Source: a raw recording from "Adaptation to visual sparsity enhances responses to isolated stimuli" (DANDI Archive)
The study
The authors ask how neurons of the Drosophila motion-vision pathways adapt to stimulus sparsity, that is, whether contrast changes are rare and isolated or dense. Genetically targeted ON- and OFF-pathway cell types were imaged by two-photon microscopy in living, head-fixed flies viewing light and dark patterns.

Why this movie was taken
It is one of many recordings across cell types and flies, not chosen for what it shows; it may be uneventful. Tm2 neurons (OFF-pathway medulla cells) express GCaMP6f (R28D05AD, UAS-GC6f; R82F12DBD), brighter when calcium rises. Female, 2-7 days old; one optic-lobe plane. Top: fluorescence. Bottom: difference from each pixel's median in this clip (grey none, white brighter, black dimmer). One minute, starting 2.8 min into a 15 min recording; 195 frames, each averaging 4 raw frames, about 0.31 s apart at the stated 13 frames/s (the file also gives 3). Smoothed, background-subtracted, fixed contrast; bleaching uncorrected. Speckle is photon noise; paired black and white edges may be tissue motion, faint stripes stray stimulus light. Stimulus identity and times are not recorded; scale unknown; orientation may be rotated or mirrored.

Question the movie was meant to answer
Does Tm2 calcium fluorescence change during this minute of a visual stimulation experiment, and if so where, when and in which direction?

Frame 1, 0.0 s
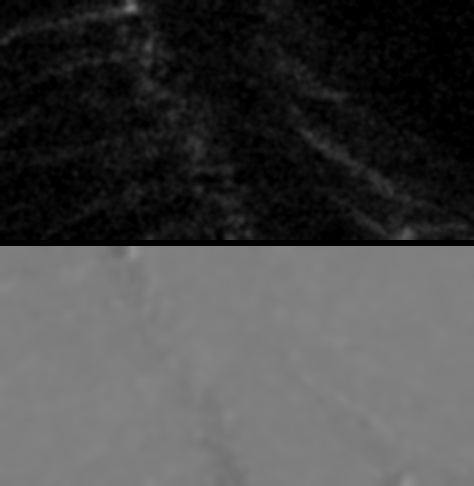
Tm2 neurons repeat column by column across the medulla, and each carries signals about one small patch of visual space. From other work, photoreceptor signals reach Tm2 mainly through L2. Tm2 depolarises transiently when its patch darkens, calcium enters through voltage-gated channels, and the axon releases acetylcholine in the lobula onto T5, the first direction-selective cells of the OFF pathway. GCaMP6f reports that calcium, though more slowly than the voltage. The experiment asks whether the size of this response depends on how sparse or dense the contrast changes have been.

At the start, the Tm2 population appears to be at low calcium. Slender neurites run roughly side by side into a diffuse, patchy band, while thicker strands gather on the other side. In EM reconstructions Tm axons cross the medulla, give off columnar arbors in certain layers, then bundle in the second optic chiasm toward the lobula (PMC6797552), where Tm2 ends (PMC6338461). Processes on both sides of the band therefore favour a layer of medulla arbors, with axon bundles leaving for the lobula, though without orientation or scale this is only probable. No column stands out as active. Part of the band lies slightly below its one-minute median, which could mean calcium is lower than it will usually be, but paired light and dark edges at the brightest spot point to a small tissue shift that could also produce this.

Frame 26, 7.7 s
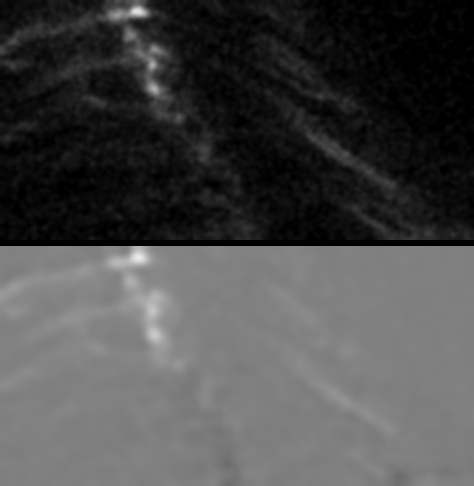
Tm2 calcium now rises in brief, local groups of neighbouring columns rather than across the whole population. The first end's tip and nearby beads light at 0.3–0.6 s, and a compact middle group follows at 1.5 s. By 3.7 s beaded arbors brighten from the first end toward the middle, and at 5.2 s that end has dimmed while the middle and nearer part of the far stretch are raised. The first end lights again at its tip at 6.5 s and over several neighbouring beads at 7.7 s, the strongest rise so far for the band as a whole, while the far stretch is slightly below its median.

Within this shifting pattern the far end often brightens about 0.3 s after the tip (2.8 then 3.1 s, 4.3 then 4.6 s, 5.8 then 6.2 s). Because Tm2 columns map visual space, this order probably follows darkening that crosses successive patches, from a moving edge or ordered flashes; without stimulus times I cannot choose. Slender neurites joining the active stretch brighten with it, which favours calcium within these cells over tissue shift. Upper strands on the other side brighten with the tip at 2.8 and 6.5 s, so they may be axons of the same columns, although the tissue is also moving. Most local rises fade within about half a second, fitting Tm2's known transient OFF response.

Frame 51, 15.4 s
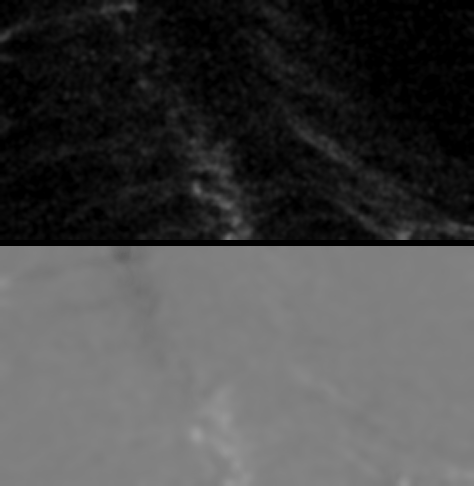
Tm2 calcium falls back at the first end, and the active zone then jumps repeatedly to the middle and far columns. The tip and beads stay raised to 8.9 s with their joining neurites, each bout followed about 0.3 s later by the far end (8.6 and 9.2 s), and most of the band is near or below its median by 9.8–10.5 s. At 11.7 and 12.9 s nearly the whole band is low. This may be simply rest, since the median includes active periods; brightening, which lowers Tm2 calcium in other recordings (PMC8371135), is an alternative.

Between those lows, at 12.3 s, the middle and nearer far stretch light strongly for about half a second, while the first end stays low. The far stretch lights again at 14.2 s, empties at 14.5–14.8 s, and returns at 15.1–15.4 s with the first end still dim. These are separate transients, a little weaker for the band as a whole than the one at 7.7 s. Darkening has probably reached other patches of visual space; weaker contrast, adaptation or focus could each explain the smaller size.

Upper strands on the other side brighten at 10.2–10.8 s, as the tip and its long neurite light, and dim with the band at 11.4–11.7 s. They seem to follow the first end's columns more than the band as a whole. Repeated tissue shifts make small changes there uncertain.

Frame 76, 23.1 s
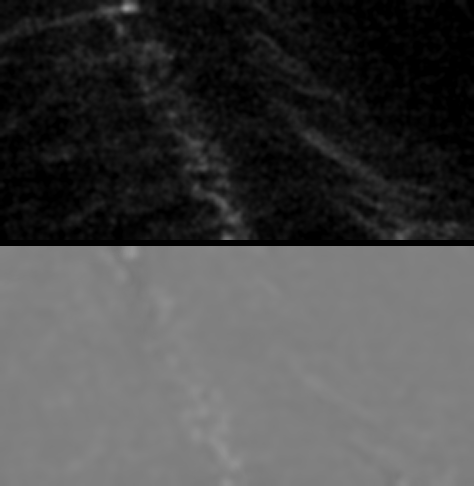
Tm2 calcium makes several more brief rises, and they tend to start at the first end and reach the far end about 0.3 s later. The tip and its beads light at 16.0 s and the far end at 16.3 s, and at 16.9 s the middle and nearer far stretch respond strongly. The first end is raised at 18.2–18.5 s, the far end at 18.8 s, and by 19.1 s nearly the whole band is below median. The tip lights strongly at 20.3 s, leaving only the outermost far stretch bright at 20.6 s. The broadest rise of the interval begins at the tip and beads at 21.5 s and fills the middle through the far stretch at 21.8 s. A slender neurite joining them brightens too, supporting real calcium entry. The band is back near its median by 22.5 s, again a transient, and the middle to far stretch is modestly raised once more at 23.1 s.

This order probably reflects darkening that crosses neighbouring patches from those of the first end to those of the far end, though ordered flashes would also fit. Responses vary in extent without shrinking steadily, which argues against a progressive loss of responsiveness so far.

A main strand on the other side looks sharp at 19.1 s while the band is low, but the whole tissue is displaced then and the strand is no brighter than usual, so this is position rather than an opposite response.

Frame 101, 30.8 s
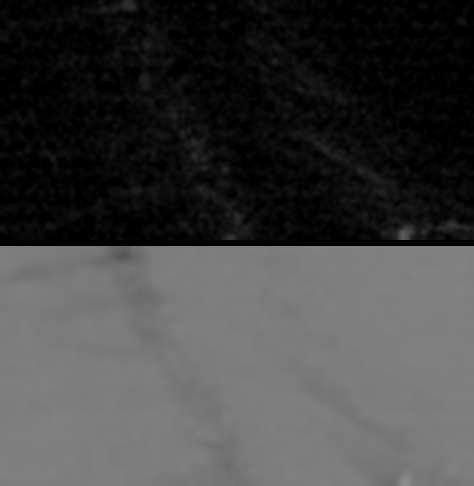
Tm2 calcium rises several more times in shifting groups of columns, then drops across the whole band. At 24.0 s the middle lights, at 24.3 s the tip of the first end lights strongly together with its long neurite, and the far end follows at 24.6 s; by 25.5 s most of the band is low. Calcium returns to the tip at 25.8 s and to a compact middle group at 26.8–27.1 s. The tip and first beads light at 27.4 s and the far end at 27.7 s, the same order as before, and at 28.0–28.3 s the tip and then the neighbouring segment are active while the far stretch falls. Darkening that crosses the patches from the first end's toward the far end's probably drives the repeats; the isolated middle groups suggest smaller or separate events as well.

From 28.9 to 30.8 s the band, joining neurites and strands on the other side are all dim, with the band at about 40% of its earlier average. Rest, or inhibition during brightening, could lower Tm2 calcium throughout these cells. Faint stripes that may be stray stimulus light are strongest near this time, which fits a change in the display but does not prove one. The shared loss also allows a focus change. The strands brightened with the tip at 24.3 s and dim with it now, as expected if they are axons of the same cells.

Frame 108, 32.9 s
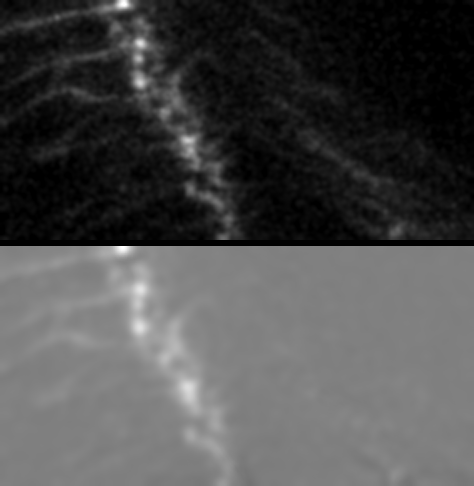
Tm2 calcium now rises across nearly the whole band, the broadest response so far, after almost 4 s in which the population stayed low. The columns remain below median through 32.3 s. At 32.6 s the first end's tip, neighbouring beads and joining neurites lead, while the middle and far stretch are still low. By 32.9 s arbors from the first end through the nearer far stretch are bright, and several slender neurites light with them, but the outermost far end has only just reached its median.

Such wide recruitment suggests darkening of a large part of visual space, with L2-driven depolarisation opening calcium channels in many Tm2 cells. The first end's lead and the outermost far end's lag repeat the earlier order and favour a fast-moving dark edge, although differing local delays would also fit and the sampling is too coarse to measure a speed. The long quiet period may also have let the pathway recover from adaptation, but that is a guess.

Strands on the other side rise already at 32.6 s, with the first end, and roughly double from their quiet level, while the band rises about sevenfold. A shared focus change cannot easily explain that difference, though the tissue does begin to shift sideways as activity returns.

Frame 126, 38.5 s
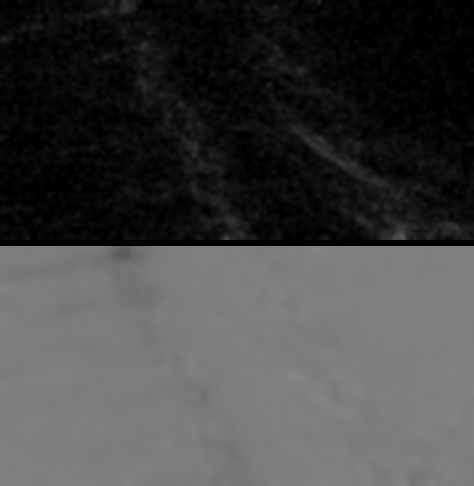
Tm2 calcium rises across nearly the whole band twice more, each time from the first end toward the far end, then collapses. The response at 32.9 s reaches the far end at 33.2 s; beads near the first end gain again at 33.5–33.8 s, and by 34.2 s the band is near or below its median. The second rise starts at the tip at 34.5 s, fills the band by 34.8 s and peaks at the far end at 35.1 s. Tm2 therefore shows no obvious loss of response over these two seconds, although unknown stimulus strength prevents a real test of adaptation.

Small local rises follow, near the first end at 35.7 s and in the middle at 36.6 s. The third broad rise starts at the tip at 36.9 s, fills the band at 37.2 s and is strongest at the outermost far end at 37.5 s. Three runs in the same order fit dark edges that cross the same patches in the same direction, though a repeated pattern of flashes could do so too. The far end's peak grows from one run to the next, which could mean stronger darkening there, recovery of gain, or a better position after the tissue shifted at about 33 s.

By 38.5 s the whole band is slightly below median, so calcium entry has largely stopped and clearance is quick. A main strand on the other side stays visible, arguing against complete loss of focus.

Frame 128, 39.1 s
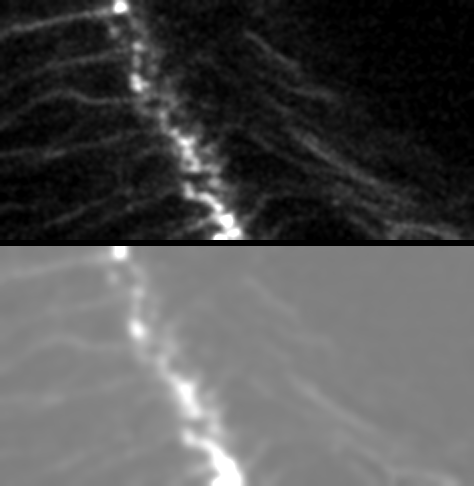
Tm2 calcium sweeps back through the band within about 0.6 s, as active columns are recruited from the first end toward the far end. From the population-wide low at 38.5 s, the tip, its neighbouring beads and the middle light first at 38.8 s, while the outermost far end is still slightly below median. By 39.1 s that far end is the brightest part, and the tip's long neurite has already begun to dim.

This repeats the order of the earlier broad rises, with the front now caught partway along. Because neighbouring Tm2 cells view neighbouring patches, a dark edge crossing the visual field probably activates L2 and then Tm2 column by column; a near-simultaneous darkening with different local delays or strengths remains possible. The response is the strongest so far, so Tm2 shows no obvious fatigue.

Strands on the other side also brighten, the upper ones nearly doubling at 38.8 s together with the first end. They probably carry calcium in axons of the same cells, though scattered light from the band and focus could contribute.

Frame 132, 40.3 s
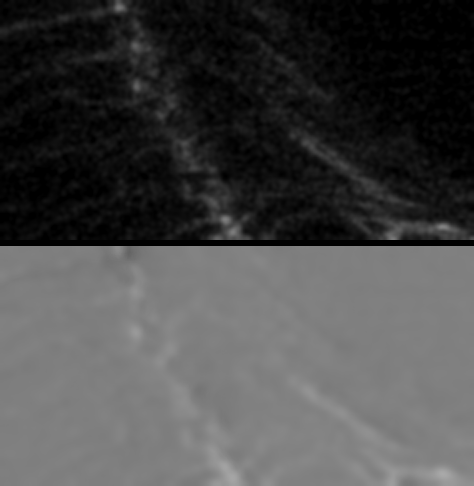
Tm2 calcium holds through 39.4 s and then drains from the whole band within about a second, so this broad OFF response is again transient. At 39.4 s a segment between the first end and the middle, with its side branches and a joining neurite, becomes brighter, although it and columns farther along were already bright at 39.1 s. Those columns probably received further darkening after the first run had passed, so a patterned stimulus, or a second edge, fits better than one simple sweep.

By 39.7 s the middle has dimmed while the far end stays bright, and by 40.3 s only weak signal remains there and in a few beads. The far end was recruited last and its calcium rose highest, so it should also empty last, though later input could help sustain it. Pumps and buffers, plus GCaMP6f's own off-rate, set this decay.

Strands on the other side stay above their usual level as the band collapses, so lost focus alone cannot explain the fall. A short process near their outer end is brightest at 39.7 s, after the band has peaked. It may be an axon of columns reached late in the run, or clear calcium more slowly.

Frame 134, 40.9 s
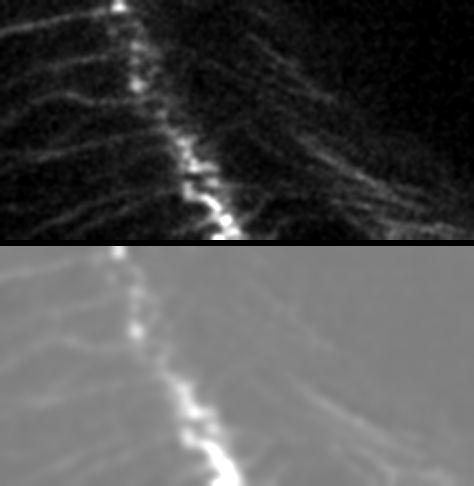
Tm2 calcium rises again from the first end toward the far end, as in each broad rise since 32.6 s. From the low at 40.3 s, the tip, its neighbouring beads and a compact middle group light by 40.6 s, with their joining neurites. The far stretch meanwhile loses its leftover signal, which fits slow clearance better than continued input there. By 40.9 s the far stretch is the brightest part, and neurites that join it have lit too, while the first end stays raised but is slightly weaker.

The repeated order strengthens the case for a dark edge crossing neighbouring patches and driving L2 and then Tm2 in turn, though ordered flashes would also fit. The start comes about 1.8 s after the last one, close to most gaps between broad rises so far, so the stimulus may be roughly periodic. The far end responds strongly despite this short gap, so no fatigue is evident.

Strands on the other side brighten modestly with the run, while the short process near their outer end fades at 40.6 s before rising again. Different strands thus follow different parts of the band, as axons from different columns would, and a single focus change could not produce this.

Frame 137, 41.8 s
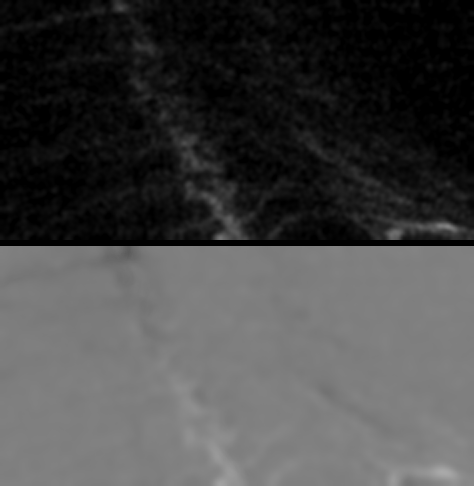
Tm2 calcium peaks and then drains from the band, ending this OFF response within about 0.6 s. At 41.2 s the far stretch is still bright and a middle group of arbors or terminals rises further, while the tip of the first end is already fading. By 41.5 s all have dropped and the joining neurites fade with them; by 41.8 s only weak signal remains in the middle to far stretch, and the tip is below its median.

Calcium therefore leaves roughly in the order it arrived, as expected if each column gets a brief, staggered L2 drive. The middle's late gain, also seen at 39.4 s, suggests that local delays or pattern details modify a simple sweep.

The strands fade in the same sequence. The upper ones dim first, with the tip, and the main one by 41.5–41.8 s, while the short process near their outer end is brightest at 41.2–41.5 s and persists, as it did at 39.7 s. A lag that repeats while the tissue is nearly still favours late or slow calcium in that process over movement bringing it into the plane.

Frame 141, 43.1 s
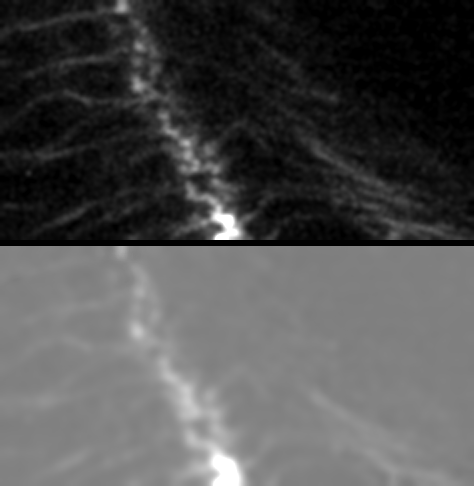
Tm2 calcium reaches a brief low across the band and then climbs steeply from the first end toward the far end, keeping the order of the earlier broad rises. Leftover signal in the middle to far stretch is gone by 42.2 s, and the band stays near or below median through 42.5 s. At 42.8 s the tip, its neighbouring beads and the middle light with their joining neurites, while the outermost far end is still slightly dim; by 43.1 s that end is by far the brightest part.

The onset follows the last one by about 2.2 s, against 1.8 s before, a one-frame difference that still fits a stimulus repeating roughly every 2 s. An edge sweeping darkness across neighbouring patches remains the likeliest drive. The far end's strong response again shows no fatigue from these repeats.

The upper and main strands on the other side rise with the first end by 42.8 s, while the short process beyond them is still losing calcium from the previous run and only rises again at 43.1 s. This timing fits axons that belong to different columns better than tissue movement.

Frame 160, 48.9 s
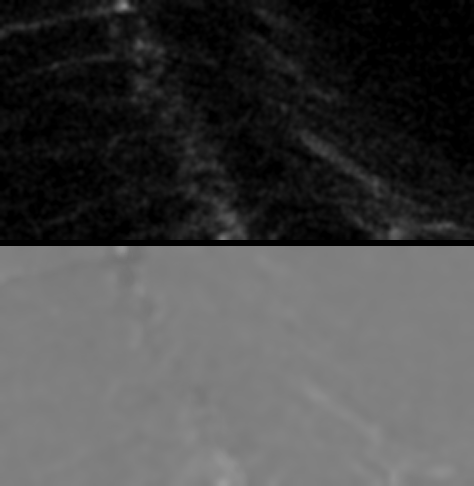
Tm2 calcium now rises in quick succession, about six runs in five seconds, so much of the band stays raised until it falls to near its median by 48.9 s. Each run still starts at the first end and reaches the far end about 0.3–0.6 s later. The far end's peak at 43.4 s is followed by renewed activity at the tip at 43.7 s, the whole band at 44.0 s and the far end at 44.3 s. The first end starts the next run at 44.9 s, just as the far end empties, and the far end peaks at 45.5 s. From 45.8 to 48.3 s runs follow at only about 0.6–0.9 s, with far-end peaks at 46.2, 46.8, 47.7 and 48.3 s.

The moments when both ends are bright, as at 47.1 s, are overlaps: the far end still holds calcium from one run while the first end begins another. Repeated darkening crossing neighbouring patches in one direction therefore still fits, now at a shorter interval than the earlier 2 s or so. Calcium does not clear fully between runs because pumps, buffers and GCaMP6f's off-rate are too slow. The far end keeps responding strongly, so this denser drive produces no obvious fatigue, although its strength is unknown.

A main strand on the other side stays slightly raised at 48.9 s, so lost focus alone cannot explain the collapse.

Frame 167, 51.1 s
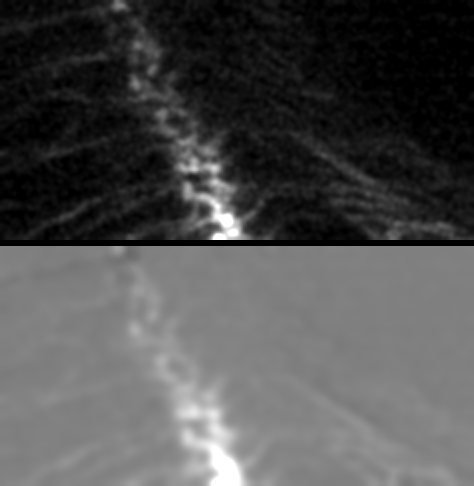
Tm2 calcium makes two more broad rises, and both travel from the first end toward the far end, now with clear lows between them. At 49.2 s the first end and middle are brightest. By 49.5 s the peak is at the far end and the first end has already dimmed, and by 49.8 s most of the band is near its median. The second rise is caught in finer steps: the first end and its neurites lead at 50.5 s, neurites joining the far stretch light by 50.8 s, and the far end peaks at 51.1 s.

This staggered recruitment of both arbors and neurites favours darkening that crosses neighbouring patches, with L2 driving each column in turn. The far-end peaks are about 1.6 s apart and similarly strong, so no fatigue shows.

A process leaving the far end toward the other-side strands brightens at both peaks, as do finer strands there, so some probably are axons of the same Tm2 cells on their way to the lobula. The upper strands are brightest with the first end, at 49.2 and 50.2–50.8 s, and fade as the far end peaks, which suggests they serve that end's columns.

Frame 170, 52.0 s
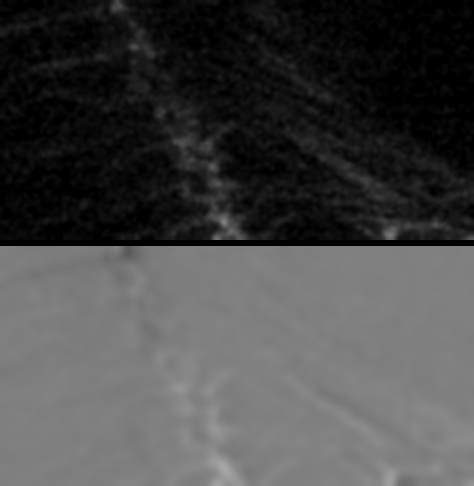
Tm2 calcium drains from the band within about a second, but in two steps. Most of the loss comes by 51.4 s, when the far end falls from its peak to a modest signal, so the strong drive there has ended and pumps, buffers and GCaMP6f's off-rate account for the fall. The decline then pauses: the tip and its long neurite recover slightly to about their median at 51.4 s, and the middle brightens at 51.7 s. Passive clearance would not raise the signal, so a weak second darkening probably reached those columns, again in the order first end then middle. By 52.0 s the first end is near or below its median and only weak signal remains from the middle to the far end.

Strands on the other side brighten slightly at 51.4 s, together with the tip, and fade as it fades. That fits axons of the first end's columns sharing the weak second response, although small focus or position shifts could add to it.

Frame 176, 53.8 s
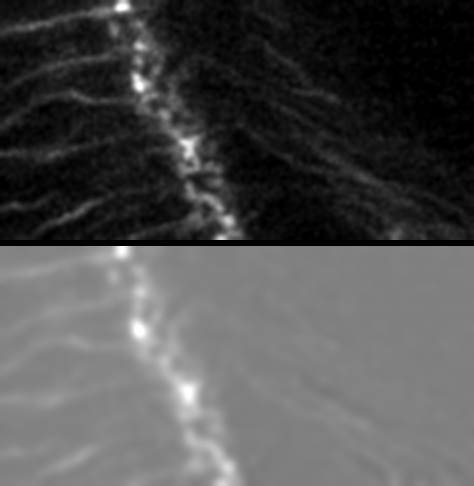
Tm2 calcium drains to a population-wide low and then rises across almost the whole band within a frame or two, one of the broadest responses so far. Before the low, a segment near the first end and one of its slender neurites brighten weakly at 52.3 s while the far end fades. Probably this is a faint further darkening of those patches, though movement could contribute. By 52.9–53.2 s most of the band is at or below median, so calcium entry has largely stopped.

At 53.5 s the tip, its neighbouring beads and its long neurite begin to light while the rest stays dim. By 53.8 s arbors or terminals from tip to far end are bright, with joining neurites along the band, as at 32.6–32.9 s. A fast dark edge, or a broad darkening to which the first end responds earliest, would drive L2 and Tm2 this way.

The main strand on the other side also falls at 53.2 s and brightens at 53.5 s, with the tip and before most of the band. It gains only modestly more at 53.8 s, while the band rises about fivefold, so refocusing cannot explain that rise.

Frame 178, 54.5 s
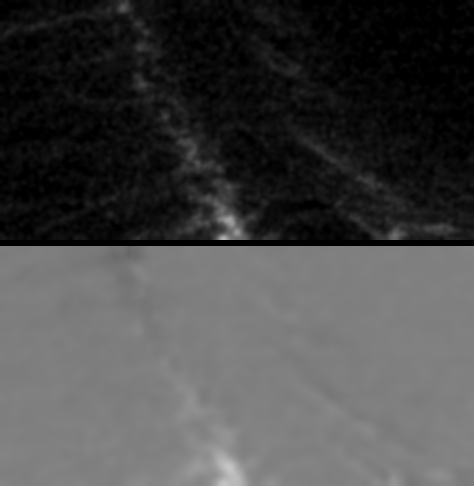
Tm2 calcium finishes another run from the first end toward the far end and then collapses. At 54.2 s the tip, its beads and their joining neurites have already faded from the broad rise at 53.8 s and the middle is weaker, while the far end climbs to its peak. By 54.5 s the far end keeps only a modest signal, the middle a faint one, and the tip is slightly below its median. The response at 53.8 s was therefore less simultaneous than it looked, which favours darkening that crosses neighbouring patches, although longer or stronger drive to the far end would also fit.

Fine processes leaving the far end toward the other side light at its peak and fade with it, supporting continuity with the same Tm2 cells. The main and upper strands instead dim at 54.2 s, as the first end does, and stay low at 54.5 s. Different strands therefore follow different ends of the band, as axons from different columns would.

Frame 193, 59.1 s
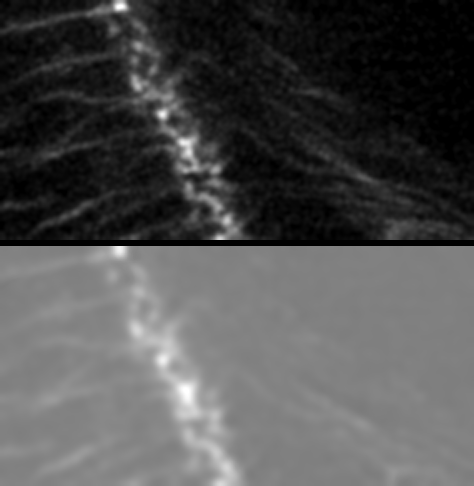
Tm2 calcium makes four more rises, and again the first end leads and the far end follows. A moderate one starts at the tip and first beads at 54.8 s and reaches the middle and far stretch at 55.1 s. A stronger one starts at the tip at 55.7 s; at 56.0 s arbors along the whole band and their joining neurites are bright, strongest at the far end. By 56.6 s most of that signal is gone, but beads near the first end stay raised with two of their neurites, and the middle gains slightly at 56.9 s, probably a weak further darkening. The band is near its median at 57.5 s.

The third rise begins at the tip at 57.8 s, fills the middle and far stretch at 58.2 s and is strongest at the far end at 58.5 s, when the tip is already below median. The fourth follows at once: the tip lights at 58.8 s while the far end empties, and by 59.1 s the tip, middle and far end are all raised. Darkening that crosses the same patches repeatedly, about 0.9–2.2 s apart, probably drives these rises. Responses late in the minute are at least as strong as at 32.9 s, so no cumulative fatigue shows.

The main strand stays sharp at 57.5 s, so lost focus cannot explain that low.

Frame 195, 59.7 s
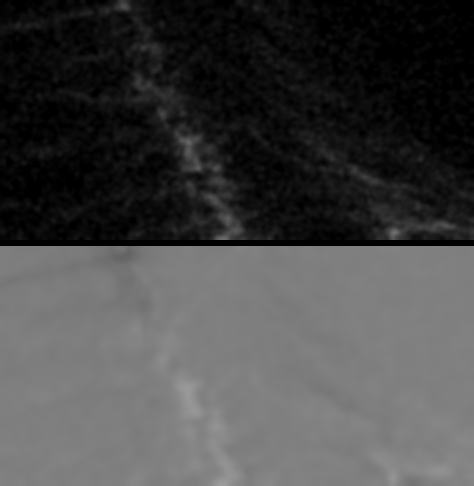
Tm2 calcium drains from the band within about 0.6 s, as the minute's last broad OFF response passes from the first end to the far end. The first end empties fastest: its tip, neighbouring beads and long neurite have lost most of their signal by 59.4 s, while the outermost far end rises slightly to its peak. By 59.7 s only modest signal remains from the middle to the far end, the joining neurites have almost vanished, and the tip is below its median. Drive to the far columns therefore began and ended later. Their signal at 58.5 s belonged to the previous run and had largely cleared by 58.8 s, so this is a second response there and not one prolonged one.

The main strand dims with the first end while the short process near its outer end brightens at 59.4 s and starts to fade at 59.7 s, as it did during the fall at 41.2–41.8 s. This recurring lag behind the band favours late or slow calcium in that process, although small shifts may sharpen its edges. Modest movement cannot easily explain such a graded loss along the band.

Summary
Tm2 neurons tile the medulla, each viewing a small patch of visual space. From other work, darkening reaches them mainly through L2, depolarises them briefly, opens calcium channels and drives acetylcholine release onto T5. GCaMP6f follows that calcium with some lag.

The band, probably a layer of medulla arbors, began at low calcium (0 s). From 0.3 to 28.3 s, calcium rose in brief, local groups of columns, with band-wide lows such as 11.7 and 12.9 s. From 28.9 to 32.3 s the whole population was quiet, at about 40% of its earlier average. Broad rises followed from 32.6 s, first peaking at 32.9 s and strongest near 39.1 and 45.8 s. They came about 2 s apart until 43 s, as fast as every 0.6–0.9 s from 45.8 to 48.3 s, then 0.9–2.7 s apart. Nearly all ran from the first end to the far end, and most decayed within a second where runs were well separated. Late peaks showed no obvious fatigue. Successive darkenings probably drove these rises, but no stimulus record confirms it.

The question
Yes: Tm2 fluorescence changes repeatedly, mainly as transient increases along the beaded band and in slender neurites joining it. Rises are local until 28.3 s, then mostly band-wide from 32.6 s; the 32.9 and 40.9 s frames show this clearly against the lows at 0 and 53.2 s. The sustained decrease at 28.9–32.3 s involves band, neurites and strands together, so rest, inhibition by brightening or a focus change could each explain it. Strands on the other side change less but consistently from 32.6 s: the upper ones follow the first end, and the short outer process trails the band by about 0.3 s. They are probably axons of the same cells heading for the lobula.

The movie answers where, when and in which direction clearly for the band, and partly for the strands. It cannot say which stimulus caused each rise, or test adaptation to sparsity.

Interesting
1. Local responses give way to broad ones after the quiet spell. The tip's peaks are similar before and after, but the far end's grow about fourfold. A new stimulus epoch is likeliest; a change in Tm2 gain or the fly's state is possible. The tissue also shifted sideways at 32–33.5 s, by about 3% of the field width, and then moved less, so state or imaging plane may have changed too. The switch is clear, its cause is not. Aligning stimulus and behaviour logs, then repeating one fixed stimulus, would separate these.

2. The far end lags the first end by one frame, about 0.3 s, throughout the minute (correlation 0.55 before the quiet spell, 0.82 after). In another Tm2 recording of this dataset signals along the band ran the other way, so the order is probably not built into scanning or anatomy. A dark edge crossing neighbouring patches could explain it. I am fairly sure of the order, less of the edge. Receptive-field mapping, reversed edges and faster imaging would test it.

3. When runs crowd together (45–48 s), calcium does not return to baseline between them, yet far-end peaks stay high. If the stimulus was denser then, Tm2 calcium shows little rapid adaptation to it; a stronger stimulus could hide some. Confidence is low without stimulus times. Matched contrast steps at several intervals would test it.

